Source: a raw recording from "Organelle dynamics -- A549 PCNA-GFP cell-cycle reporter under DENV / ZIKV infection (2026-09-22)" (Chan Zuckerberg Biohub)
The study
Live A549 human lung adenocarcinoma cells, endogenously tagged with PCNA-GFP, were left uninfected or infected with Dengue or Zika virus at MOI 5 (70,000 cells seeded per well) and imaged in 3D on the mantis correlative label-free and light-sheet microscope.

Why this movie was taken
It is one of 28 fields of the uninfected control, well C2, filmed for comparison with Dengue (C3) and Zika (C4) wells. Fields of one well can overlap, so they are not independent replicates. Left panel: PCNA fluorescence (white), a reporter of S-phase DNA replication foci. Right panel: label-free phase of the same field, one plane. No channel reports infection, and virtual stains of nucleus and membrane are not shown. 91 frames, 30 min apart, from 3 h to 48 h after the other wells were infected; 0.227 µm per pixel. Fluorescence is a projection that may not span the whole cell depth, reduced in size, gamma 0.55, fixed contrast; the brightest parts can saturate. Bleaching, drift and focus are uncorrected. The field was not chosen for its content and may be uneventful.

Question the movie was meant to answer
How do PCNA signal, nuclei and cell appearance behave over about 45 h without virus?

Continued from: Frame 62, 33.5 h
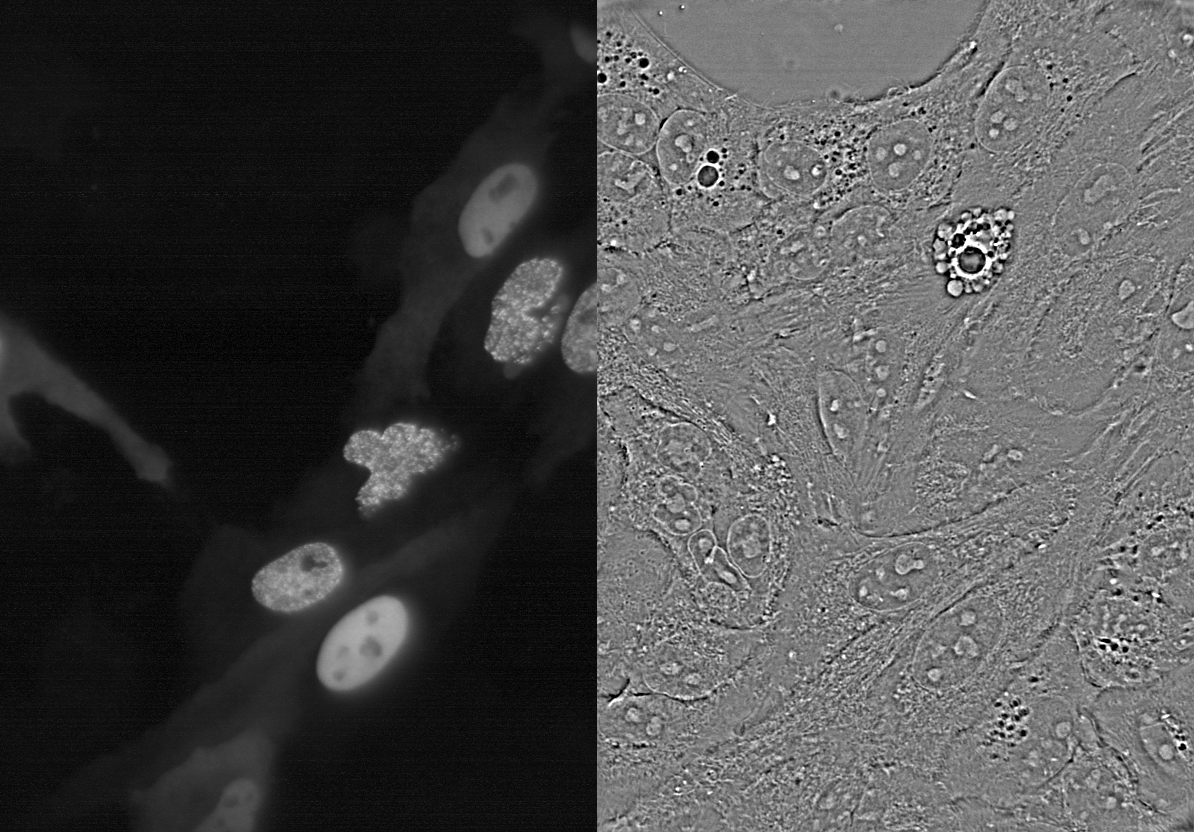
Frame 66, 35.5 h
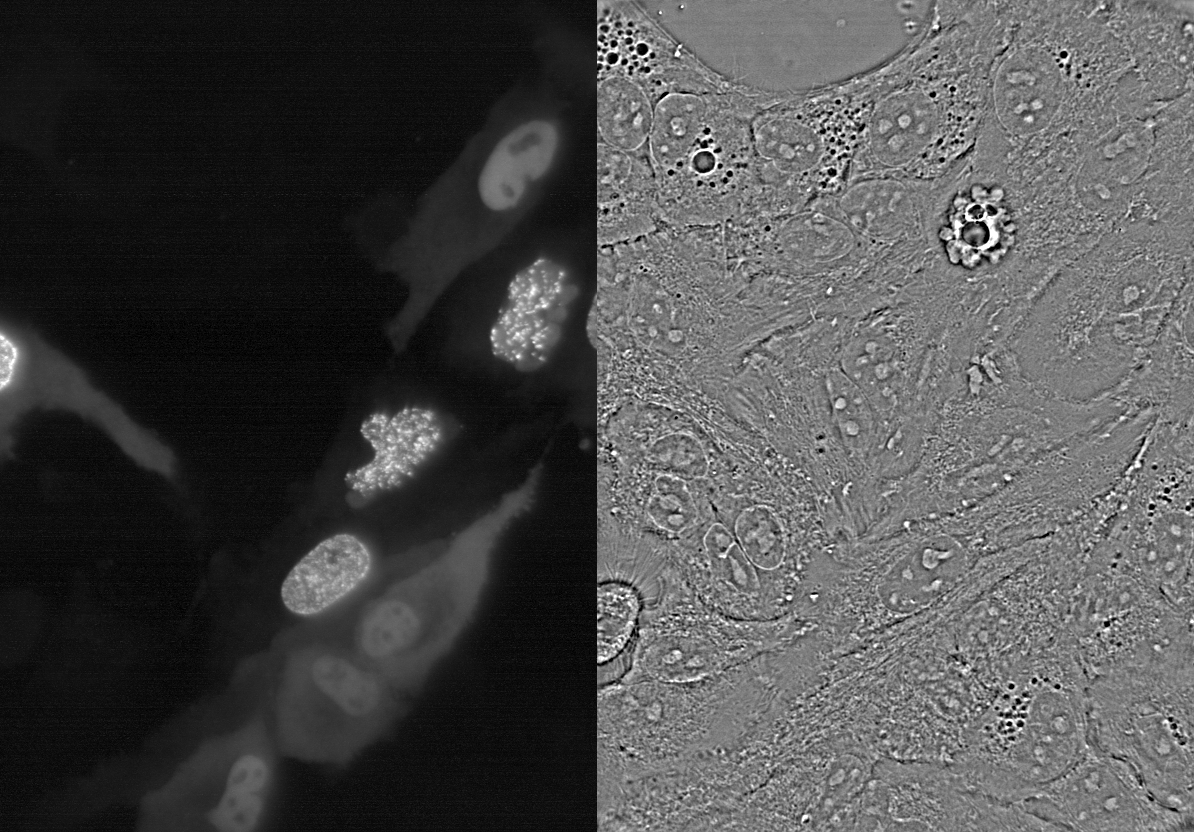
The lowest labelled cell divides, confirming that its smooth PCNA since about 31.5-32.0 h marked G2, which lasted some 2-2.5 h, as in the uppermost cell. By 34.0 h its envelope has broken down and PCNA fills a still-elongated cell. By 34.5 h it has cleaved into two blebbed bodies with dim centres, probably chromosomes excluding PCNA. By 35.0 h both daughters are spreading, with small PCNA-enriched nuclei and a large cytoplasmic pool, so import has resumed.

The lobed sisters move toward late S, about 12.5-13.5 h after onset: their foci coarsen and brighten while the pool between them fades. The upper sister's focus-free bulge grows and the lower gains one by 35.5 h, suggesting PCNA-filled blebs with little replicating chromatin, where a weakened envelope bulges. The left oval nucleus gains a clearer rim, approaching mid-S at 7.5 h.

The uppermost daughter stays in G1. At the left edge, a replicating nucleus with a bright rim enters view and a separate, weakly labelled cell rounds on retraction fibres, probably entering mitosis.

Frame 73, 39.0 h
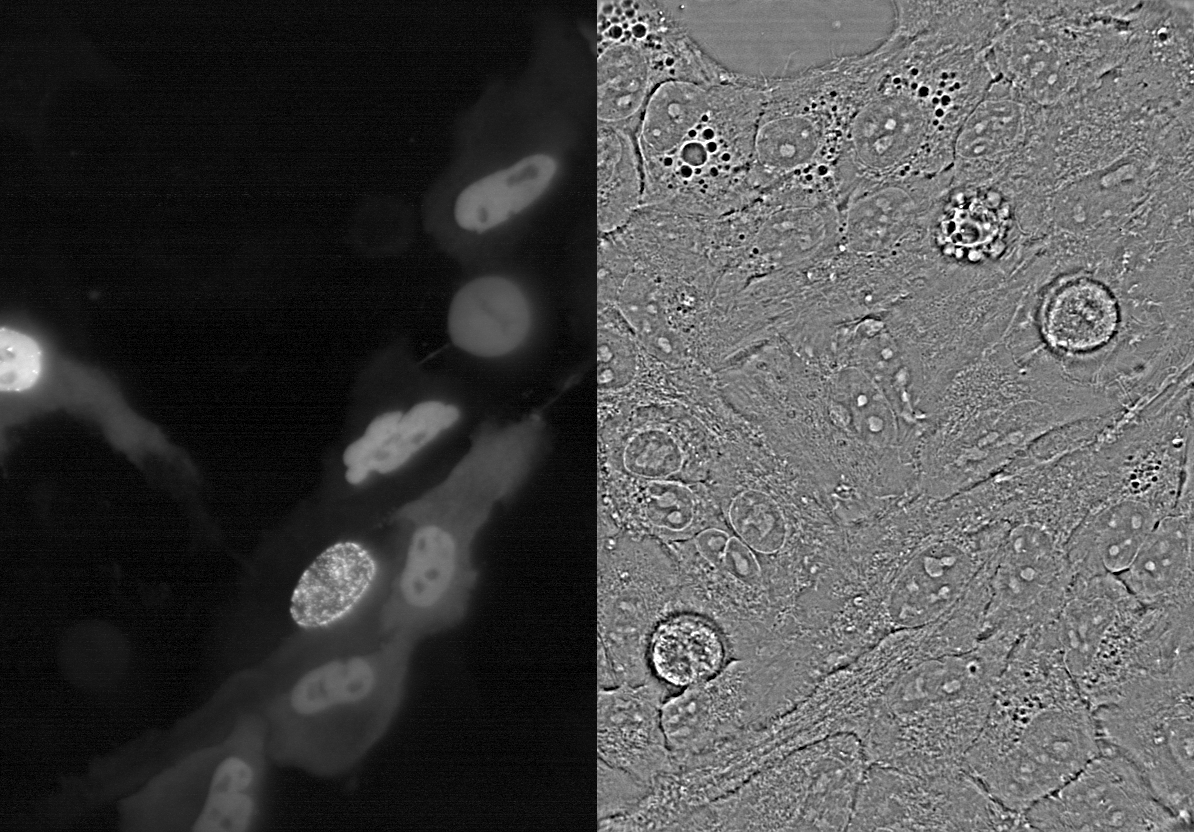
The upper lobed sister completes S phase, passes through G2 and enters mitosis, so its misshapen nucleus has not stopped the cycle. Its coarse foci at 35.5 h shrink to a few spots by 36.0 h and are gone by 36.5 h, giving an S phase of about 14 h and a G2 of about 2 h. Once foci clear, its bulges form a row of lobes as PCNA-rich as the main nucleus, so they share its nucleoplasm. PCNA fills a still-spread cell at 38.5 h; unlike the earlier leaks, this is true envelope breakdown, because by 39.0 h the cell is a sphere with a thin PCNA-excluding bar, probably the metaphase plate seen edge-on.

Its sister keeps scattered late foci at 38.0 h and is almost smooth by 38.5 h, so their one-hour lag has widened to about two. The left oval nucleus gains coarser clumps about 11 h into S, moving from mid toward late. The left-edge nucleus holds coarse clumps until 38.5 h and is mostly diffuse with few foci at 39.0 h, nearing S-phase exit.

The newest daughters enlarge focus-free nuclei in G1. The rounded left-edge cell becomes paired blebbing bodies by 36.5 h, supporting division. A weakly labelled upper cell rounds at 37.0 h and re-spreads, and another is rounded at 39.0 h.

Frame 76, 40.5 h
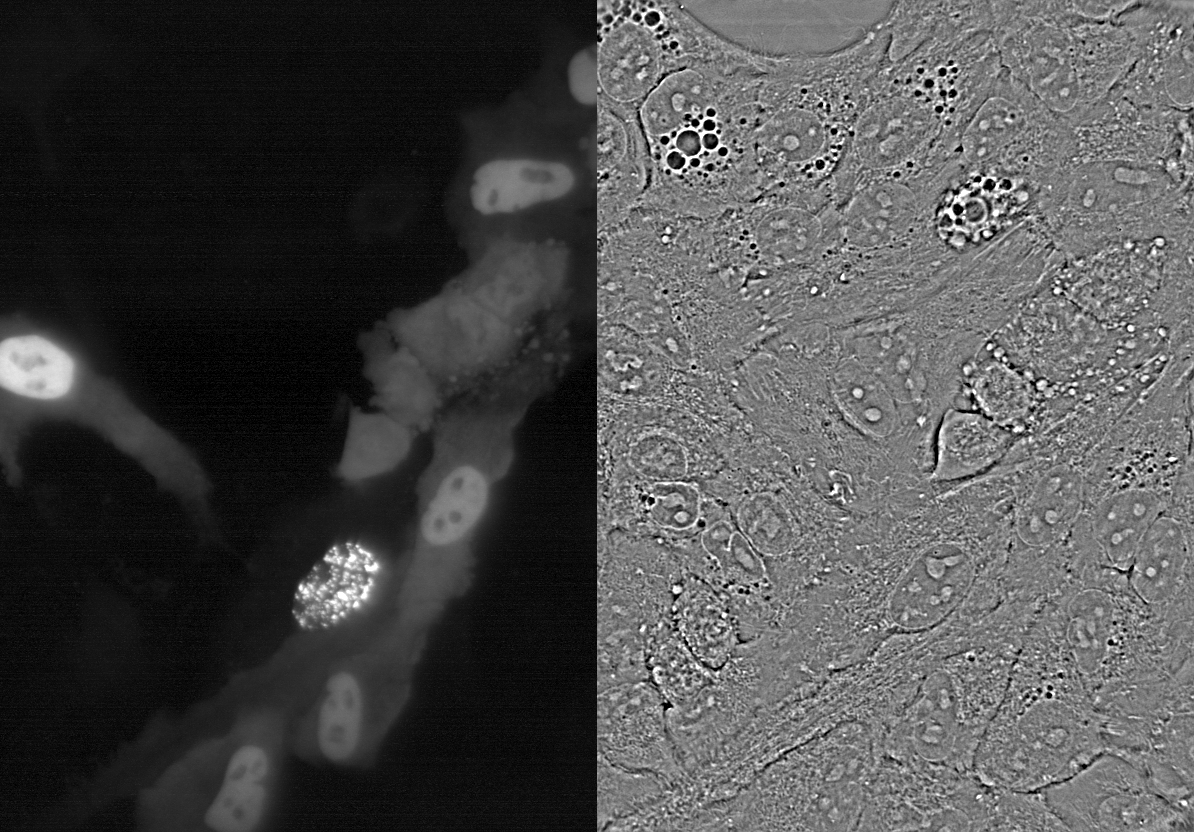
The lobed sisters both divide, an hour apart. The upper one, in metaphase at 39.0 h, has cleaved into two joined bodies by 39.5 h, confirming that its PCNA-excluding bar was the plate. The lower keeps PCNA in its lobed nucleus at 39.5 h, is a sphere with a plate at 40.0 h and a blebbed pair by 40.5 h. Its G2 lasted only 1-1.5 h, so it partly made up its later S-phase exit.

An hour after cleavage, the upper sister's daughters have spread, but their nuclei are only faintly PCNA-enriched, unlike other newborns here within half an hour. Their mother and aunt behaved differently, importing PCNA promptly after their own birth and leaking only hours later. This earlier failure could mean slow envelope sealing or weak import, though rapid flattening could lower contrast.

The left oval nucleus gathers its PCNA into bright, separated clumps 12.5 h after onset, as expected in late S. The left-edge nucleus loses its last foci, probably entering G2. The weakly labelled cell at lower left becomes two blebbing bodies by 40.0 h, then flattens, completing division.

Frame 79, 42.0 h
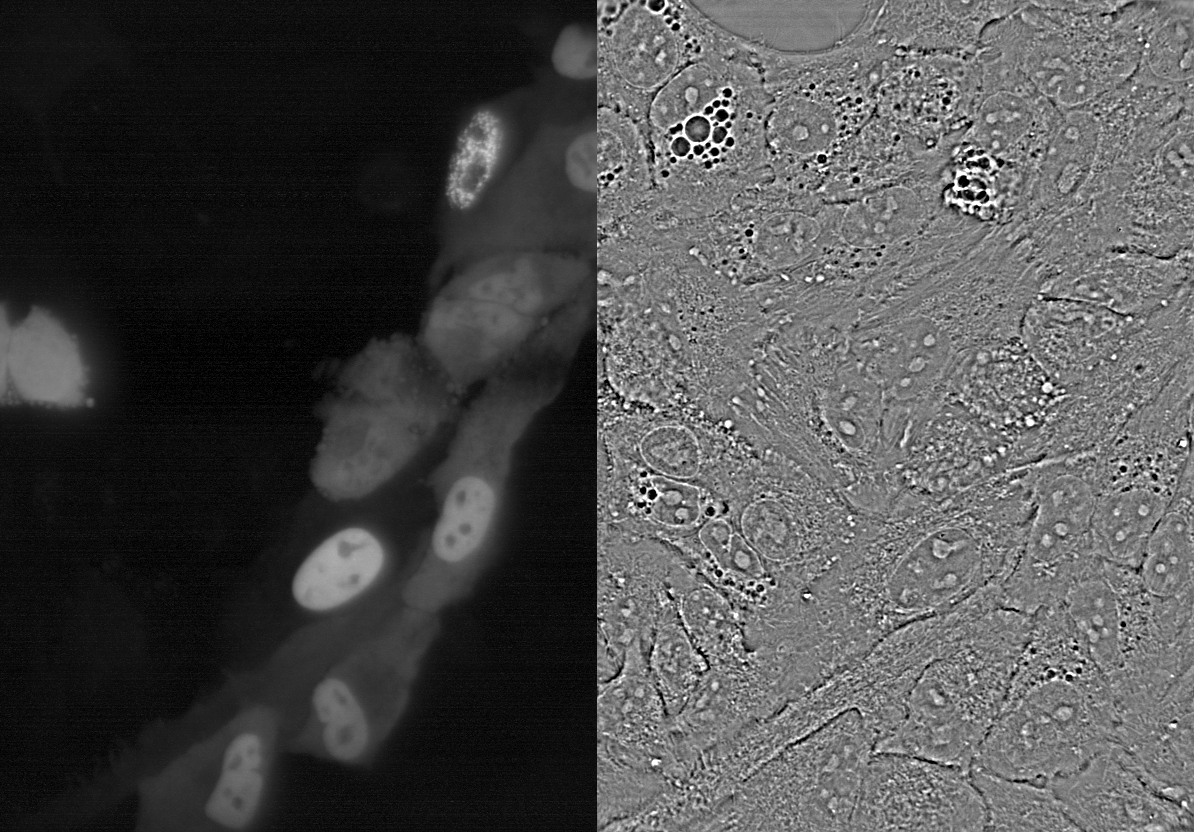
The left oval nucleus finishes replicating and enters G2. Its bright late-S clumps at 40.5 h give way by 41.0 h to a diffuse pool with small foci, mostly near the rim, and the nucleus is smooth by 42.0 h, giving an S phase of about 13-13.5 h.

The left-edge cell confirms its G2 by dividing. It looks slightly mottled at 41.0 h, perhaps from condensing chromatin, is a sphere with a PCNA-excluding metaphase plate at 41.5 h, and is a blebbed, cleaved pair by 42.0 h.

The uppermost nucleus is smooth at 41.0 h but shifts, turns and fills with foci by 41.5 h. If this is the daughter born near 28 h, it starts S phase after about 13.5 h of G1.

The lower lobed sister's daughters spread with barely enriched nuclei 1.5 h after cleavage, like their cousins, strengthening the case for poor import or sealing in this lineage. A weakly labelled upper cell rounds on retraction fibres and flattens by 42.0 h, probably dividing.

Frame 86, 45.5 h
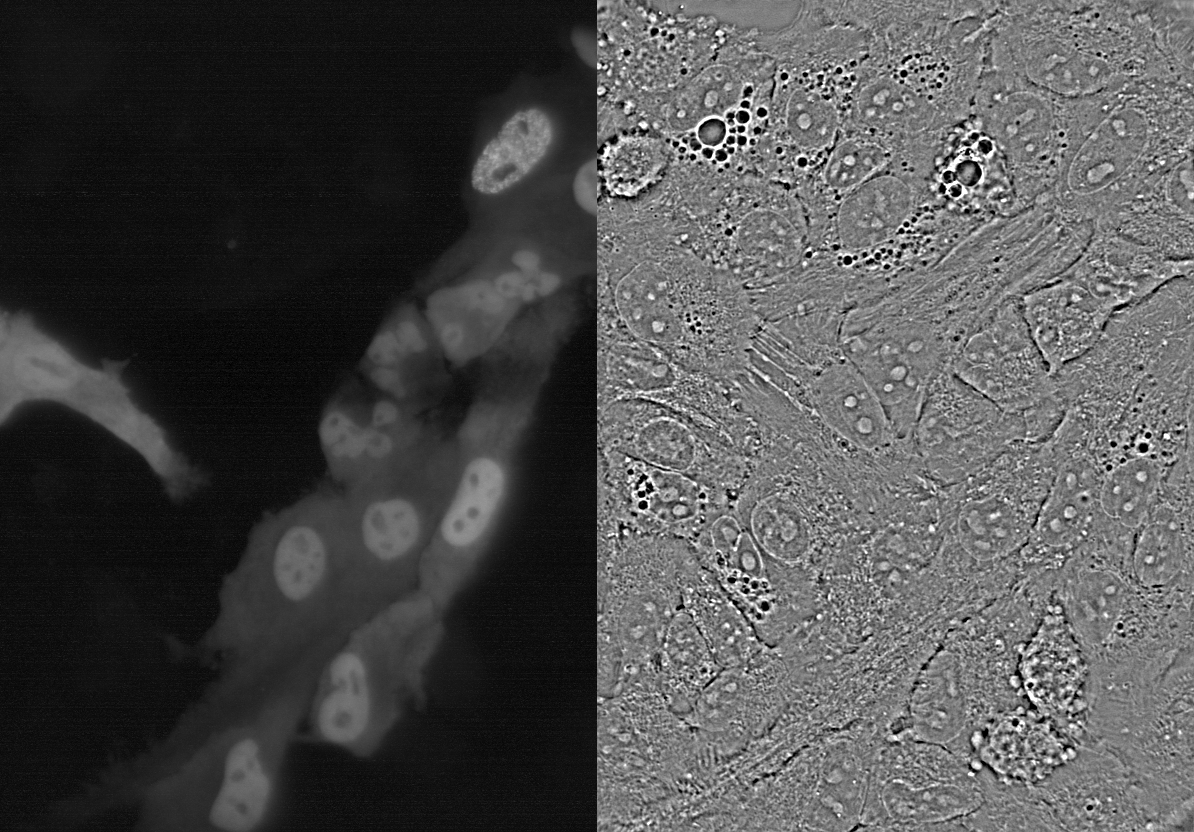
The left oval cell divides, confirming that its smooth PCNA marked G2, which lasted about 2 h. Its nucleolar gaps blur and its nucleus becomes mottled at 43.0 h, probably as chromatin condenses and nucleoli disassemble. At 43.5 h it is rounded on retraction fibres, with PCNA spread through it except for a thin band, the metaphase plate. By 44.0 h two faint daughter nuclei lie in spreading cytoplasm; by 45.5 h they are smooth, clearly PCNA-enriched and have distinct nucleolar gaps.

The lobed sisters' daughters slowly gain nuclear PCNA too, so import is delayed or weak rather than absent. Their nuclei emerge as clusters of rounded lobes, some perhaps separate micronuclei, so abnormal architecture has returned after mitosis. Inherited segregation or envelope-assembly defects could explain this. Slow import is not unique to them: the left-edge daughter shows no nuclear enrichment at 42.5 h and only about 1.6-fold by 44.5 h, although it did not descend from them.

The uppermost nucleus enlarges and its foci become finer about 4 h into S, repeating the early-S pattern. The cells born near 34.5 h and the cell at the lower border remain focus-free.

The left-edge daughter extends a long process. Weakly labelled cells keep cycling: one rounded at 45.0 h is a blebbing pair by 45.5 h.

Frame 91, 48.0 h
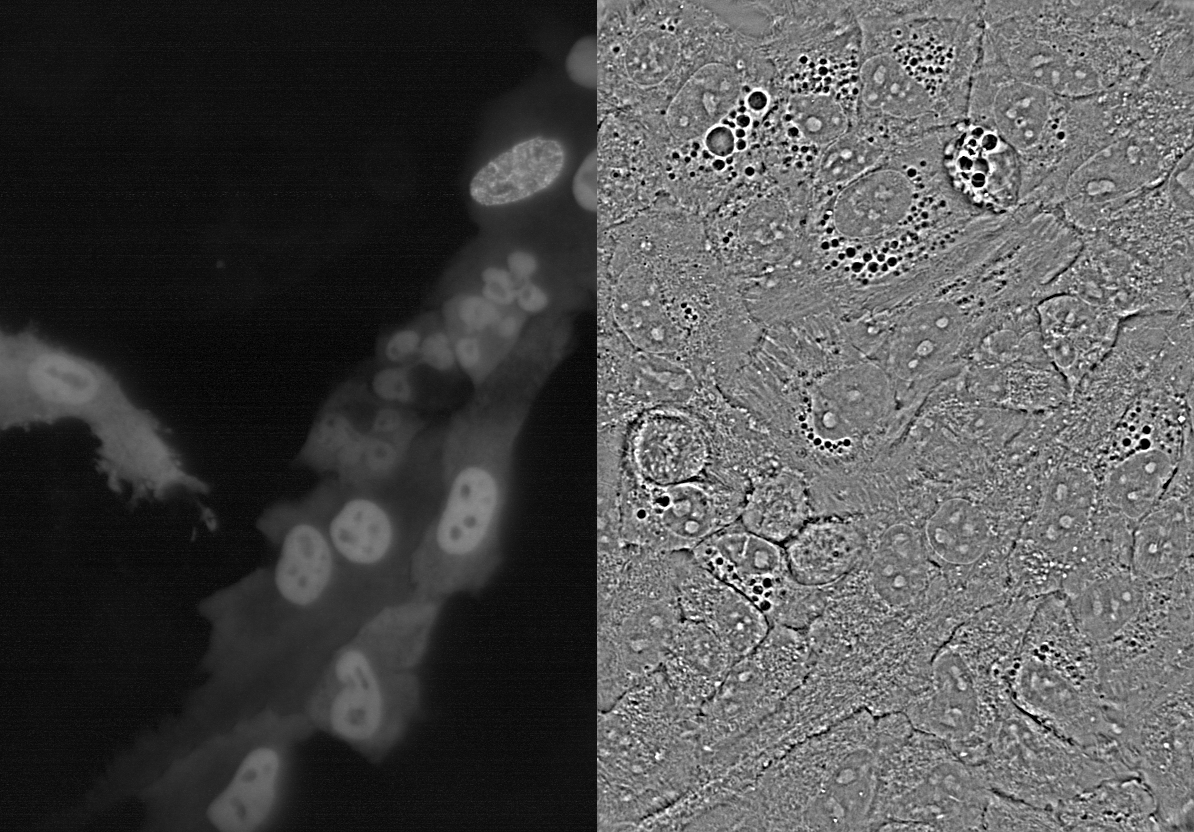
The lobed lineage leaks again, now in the generation after the lobed sisters. The lowest of their daughters holds PCNA in its rounded lobes at 46.5 h, but by 47.0 h the lobes fade to almost cytoplasmic level while the cell stays spread, and they remain weak at 48.0 h. Envelope rupture is more likely than mitosis. Its relatives' lobes grow more distinct, so their import is recovering.

The uppermost nucleus regains sharper foci and a rim about 6.5 h into S, probably approaching mid-S. The left oval cell's daughters stay smooth, as expected in G1. The cells born near 34.5 h are still focus-free after 13.5 h, one with an indented nucleus, and the cell at the lower border has shown no foci for at least 15.5 h, so it has a long G1 or has paused.

Weakly labelled cells keep dividing in the crowded monolayer: one is a sphere at 47.5 h and a pair by 48.0 h, while its neighbour has just rounded.

This uninfected field thus ends still cycling, with G1 roughly 11.5-17 h, S 13-16 h and G2 1-4 h in the few cells that completed each phase. Misshapen, leaky nuclei occur here without virus.

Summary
In these A549 cells, PCNA moves between a diffuse pool and replication forks, so its pattern times S phase. Foci are dense in early S, become finer, then gain a rim in mid-S and gather into coarse clumps in late S. The clumps clear within about an hour as PCNA unloads in G2, and envelope breakdown then spreads it through the mitotic cell.

Two cells replicating at 3 h left S phase by 6.5 and 8 h and divided by 10.5-11 h. The uppermost cell replicated from about 10 to 25 h and divided at 28 h; the lowest replicated from 16.5 to about 32 h and divided near 34.5 h. The central daughters, born near 10.5 h with nuclei that became lobed and leaky, still entered S at 22-23 h and divided at 39.5-40.5 h. The left oval cell, born near 11 h, replicated from 28 to about 41.5 h, was in metaphase at 43.5 h and divided by 44 h. Weakly labelled cells also divided throughout, and the open monolayer became continuous: cell-free area fell from about 28% of the field to almost none by 48 h.

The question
The movie answers this partly. Without virus, tagged cells keep cycling for 45 h, with G1 about 11.5-17 h, S 13-16 h and G2 1-4 h in cells that completed each phase; three others stayed focus-free for 13.5 h or more up to the end, so G1 can be longer. Dense foci (11.5 h), mid-S rim (26 h), late clumps (35.5 h) and smooth G1 or G2 nuclei (48 h) show the pattern. Most nuclei stay smooth or merely indented, but one lineage is lobed (26, 35.5, 48 h). Cells spread, crowd and gain droplets. A refractile cell blebs throughout, renewing its blebs every frame and filling with droplets; it never lyses or detaches, so it is probably alive though abnormal. No clear death is seen among tagged cells.

Only a few related cells were timed, some identities are inferred, and uncorrected bleaching and focus limit intensity comparisons. The movie cannot by itself show a viral effect.

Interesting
1. One lineage has lobed nuclei that lose PCNA enrichment in two successive generations, yet the first of these replicates and divides. Its members import PCNA promptly at birth and leak hours later, whereas their daughters are slow from birth. This could reflect a heritable segregation or lamina defect. The phenotype is clear; its cause is uncertain. It is not unique: an unrelated daughter here also imported slowly, and other uninfected fields of this well contain fragmented nuclei and failed partitioning of nuclei at division. Test with an NLS reporter, lamin and cGAS staining, and chromosome counts.

2. Sister cells start S phase within 0.5-1 h of each other, while G1 differs between families by about 4-5 h. Inherited CDK2 activity or p21 could set G1 length; in other cells, damage during the mother's S phase raises p21 in the daughters' G1 (PMC5364389). Confidence is low to moderate, with two pairs. Test by tracking many pairs with a CDK2 sensor and p21 reporter.

3. Large dark droplets are in many more cells at 48 h than at 3 h (detected droplets rise roughly tenfold), and two droplet-rich cells probably divided. They may be lipid or fluid vacuoles: in phase they have the opposite contrast to dense nucleoli, so lipid should not be assumed. Crowding, medium ageing or light stress could drive them. The increase is clear; its identity and cause are not. Test with BODIPY and a fluid-phase dye across densities, fresh medium and unilluminated wells, since droplets could otherwise be mistaken for a viral effect.

